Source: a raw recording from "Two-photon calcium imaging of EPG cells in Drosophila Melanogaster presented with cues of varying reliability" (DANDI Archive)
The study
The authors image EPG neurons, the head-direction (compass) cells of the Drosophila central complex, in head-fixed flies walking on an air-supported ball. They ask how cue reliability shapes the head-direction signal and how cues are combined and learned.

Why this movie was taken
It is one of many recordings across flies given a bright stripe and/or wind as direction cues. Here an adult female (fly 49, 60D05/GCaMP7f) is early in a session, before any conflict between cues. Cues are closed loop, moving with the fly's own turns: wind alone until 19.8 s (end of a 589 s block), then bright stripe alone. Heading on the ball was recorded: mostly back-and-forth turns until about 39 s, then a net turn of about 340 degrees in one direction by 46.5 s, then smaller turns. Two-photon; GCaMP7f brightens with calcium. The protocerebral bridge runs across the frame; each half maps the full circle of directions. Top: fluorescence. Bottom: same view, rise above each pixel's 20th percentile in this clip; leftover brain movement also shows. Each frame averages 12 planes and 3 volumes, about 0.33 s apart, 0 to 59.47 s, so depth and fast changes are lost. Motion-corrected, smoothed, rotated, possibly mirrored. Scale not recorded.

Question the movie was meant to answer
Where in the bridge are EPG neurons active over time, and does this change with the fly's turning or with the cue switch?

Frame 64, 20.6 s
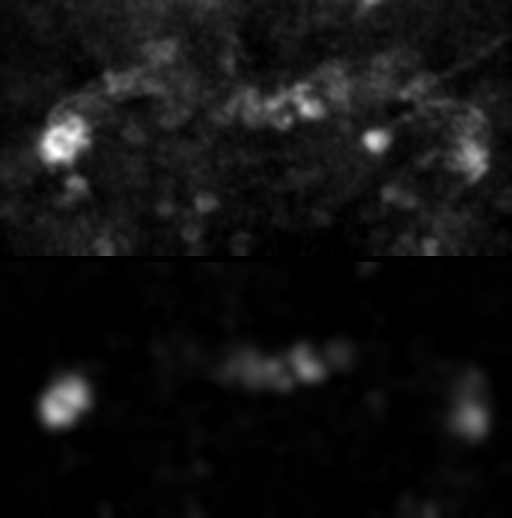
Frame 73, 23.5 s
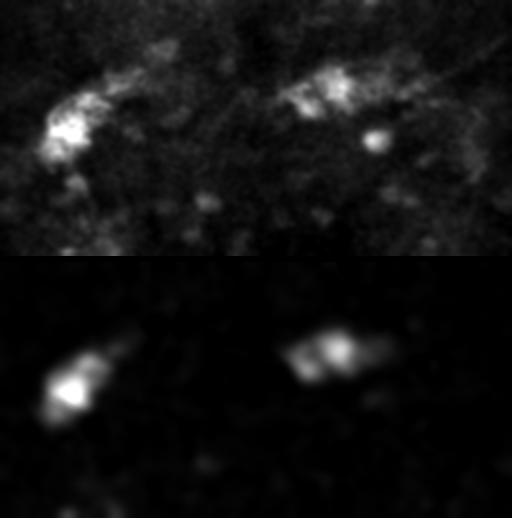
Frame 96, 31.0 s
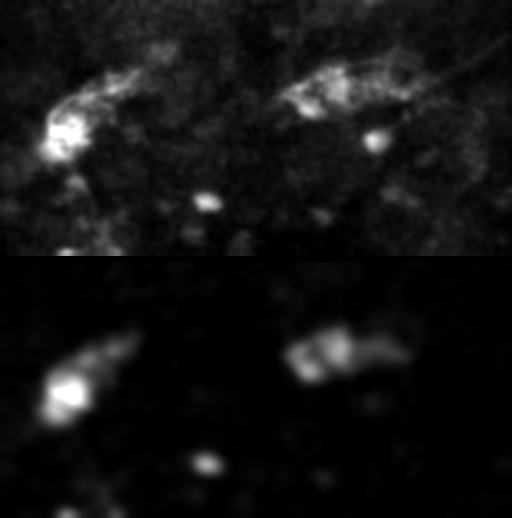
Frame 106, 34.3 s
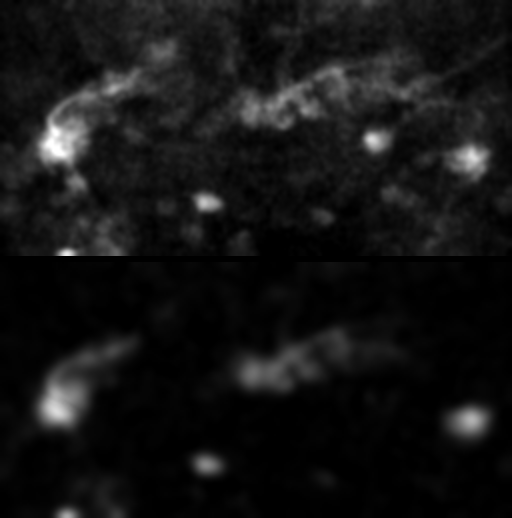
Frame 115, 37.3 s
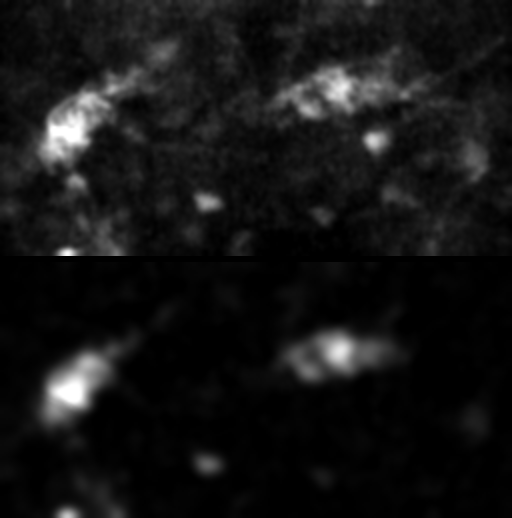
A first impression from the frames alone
Offset between EPG bump and heading moves about 50 degrees onward after wind is replaced by the stripe, and stays moved after a full lap. Under wind, the bumps rest mainly at the first half's midline end and the other half's outermost tip. After the switch they settle in the first half's outer tip and the other half's inner glomeruli. The fly's own turn of about 80 degrees explains most of the first step. By the earlier notes, the fly came back close to its wind-period heading at 25.5 and 34.5 s, yet the bumps stayed onward. The shift seems to build over several seconds instead of jumping at the switch, and it survives the lap at 39-46.5 s. A gradual shift would fit the stripe slowly pulling the compass to a stored visual offset that differs from the wind offset. It could also be one-off drift that happened near the switch.

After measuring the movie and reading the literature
One fly's compass shifted when wind became stripe
At one switch in one fly, when the only direction cue changed from wind to a bright stripe, the brain's compass pattern moved by about 50 degrees relative to the fly's own heading within about 1 to 3 seconds and stayed there through a later large turn; whether the cue change caused this is untested.

First, what is missing: this is one switch in one fly. None of five other flies gives a clean equivalent, and repeated switches, the deciding test, are not available.

Each half of the protocerebral bridge carries a copy of the compass bump. With one stable cue, the bump should hold a constant angle to heading. In fly 49 it does so twice, at two angles. Both halves agree (R 0.99), and phase follows minus heading under wind and under the stripe. Between them the offset steps by about 50 degrees, seen from either half alone and after warping the bins. At matched headings, nine of nine post-switch samples lie onward, by 59 +/- 20 degrees after lag correction; uncorrected wind-wind pairs differ by -2 +/- 16. The size is soft: a PCA ring gives 84-103 and adding a time trend gives 39 +/- 11.

The step appears at the first heading sample after the switch, and time constants from near zero to 3 s fit about equally. The slow pull described by the first reader is not supported. With bump lag removed, the shift is about +49 during the large turn.

Could processing make it? Averaging planes and 0.33 s frames blurs depth and speed but cannot easily shift both halves equally. Somata barely move. Heading every 1.5 s limits timing. A 60-s excerpt can make drift look like a step, and this is the real weakness: a random walk with the same increments does so 60% of the time.

The best reading is re-anchoring by the stripe, about 60% likely; cause and mechanism are untested. The chief rival is an integration error in the 80-degree turn coinciding with the switch. Ten other turns of 50 degrees or more left no lasting change above 21 degrees, against 43-45 here, but their cue was unchanged. Chance drift is less likely in this fly (0 of 24 6-s comparisons reach 40 degrees) but occurs in others: 5 of 24 in fly 51, and 2 of 5 9-s comparisons of 45 degrees in fly 55. Fly 51 changes by -24 at its own, reverse switch.

A stored visual offset is doubtful, since wind seems to open the recording. The source paper already says wind-alone and visual-alone offsets can differ, nearly 180 degrees in one example, and seconds-scale resets are known in mice. What remains new is the time course of one transition.

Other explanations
1) Integration error in the fast turn at 19.5-21 s, the stripe then being learned where the bump landed (about 25%). For: turn and switch coincide; bump gain depends on direction (0.87 against 0.61 after the switch); bump moved about 99 deg for an 80-deg turn. Against: of 10 other turns of 50 deg or more in fly 49 whose windows do not straddle the switch, none left a lasting change above 21 deg, against 43-45 at the switch. Those turns had an unchanged cue, so this does not test a turn made as the cue changes. 2) Drift near the switch by chance (about 12%). For: random-walk null; fly 51 has 5 of 24 6-s comparisons of 40 deg or more and fly 55 has 2 of 5 9-s comparisons of 45 deg or more without a switch. Against: fly 49 itself shows none. 3) Measurement artefact (about 3%): unequal glomeruli, lag, coarse heading samples, brain motion. Against: both halves, warp, lag, matched-heading and soma checks.

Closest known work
Nearest: PMC12321575 (opened, source paper): offsets differ between wind-alone and visual-alone blocks, which is the core of this finding. Left as new: only the seconds-scale time course of one transition, in one fly. PMC10060160 (opened, passages): mouse head-direction cells reset, fast or slowly, when a cue reappears shifted after darkness; same kind of event, other animal and manipulation. PMC12724720 (opened, passages; preprint): fly EPG bump-cue offset varies in darkness and usually returns to its stored value, a small subset remap; no wind. PMC9729112 (opened, passages): EPG-cue offset stable through dopamine-gated plasticity tests; no cue swap. PMC7507644 (wind compass) and PMC4704792 were tried and not available.

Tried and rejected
Unequal glomerulus size: does not remove the step. The fly's own turn alone: rejected by matched headings. Vanishing in the lap: the dip to +20 rises to about +49 once lag is allowed for. Build-up slower than about 3 s: worse fit. Linear drift: worse than a step (SSR 13040 against 8012), though a time trend lowers the step to 39 +/- 11. Large turns as a general cause of lasting steps: not seen in 10 other turns in fly 49. Replication: sought in 5 movies, not found.

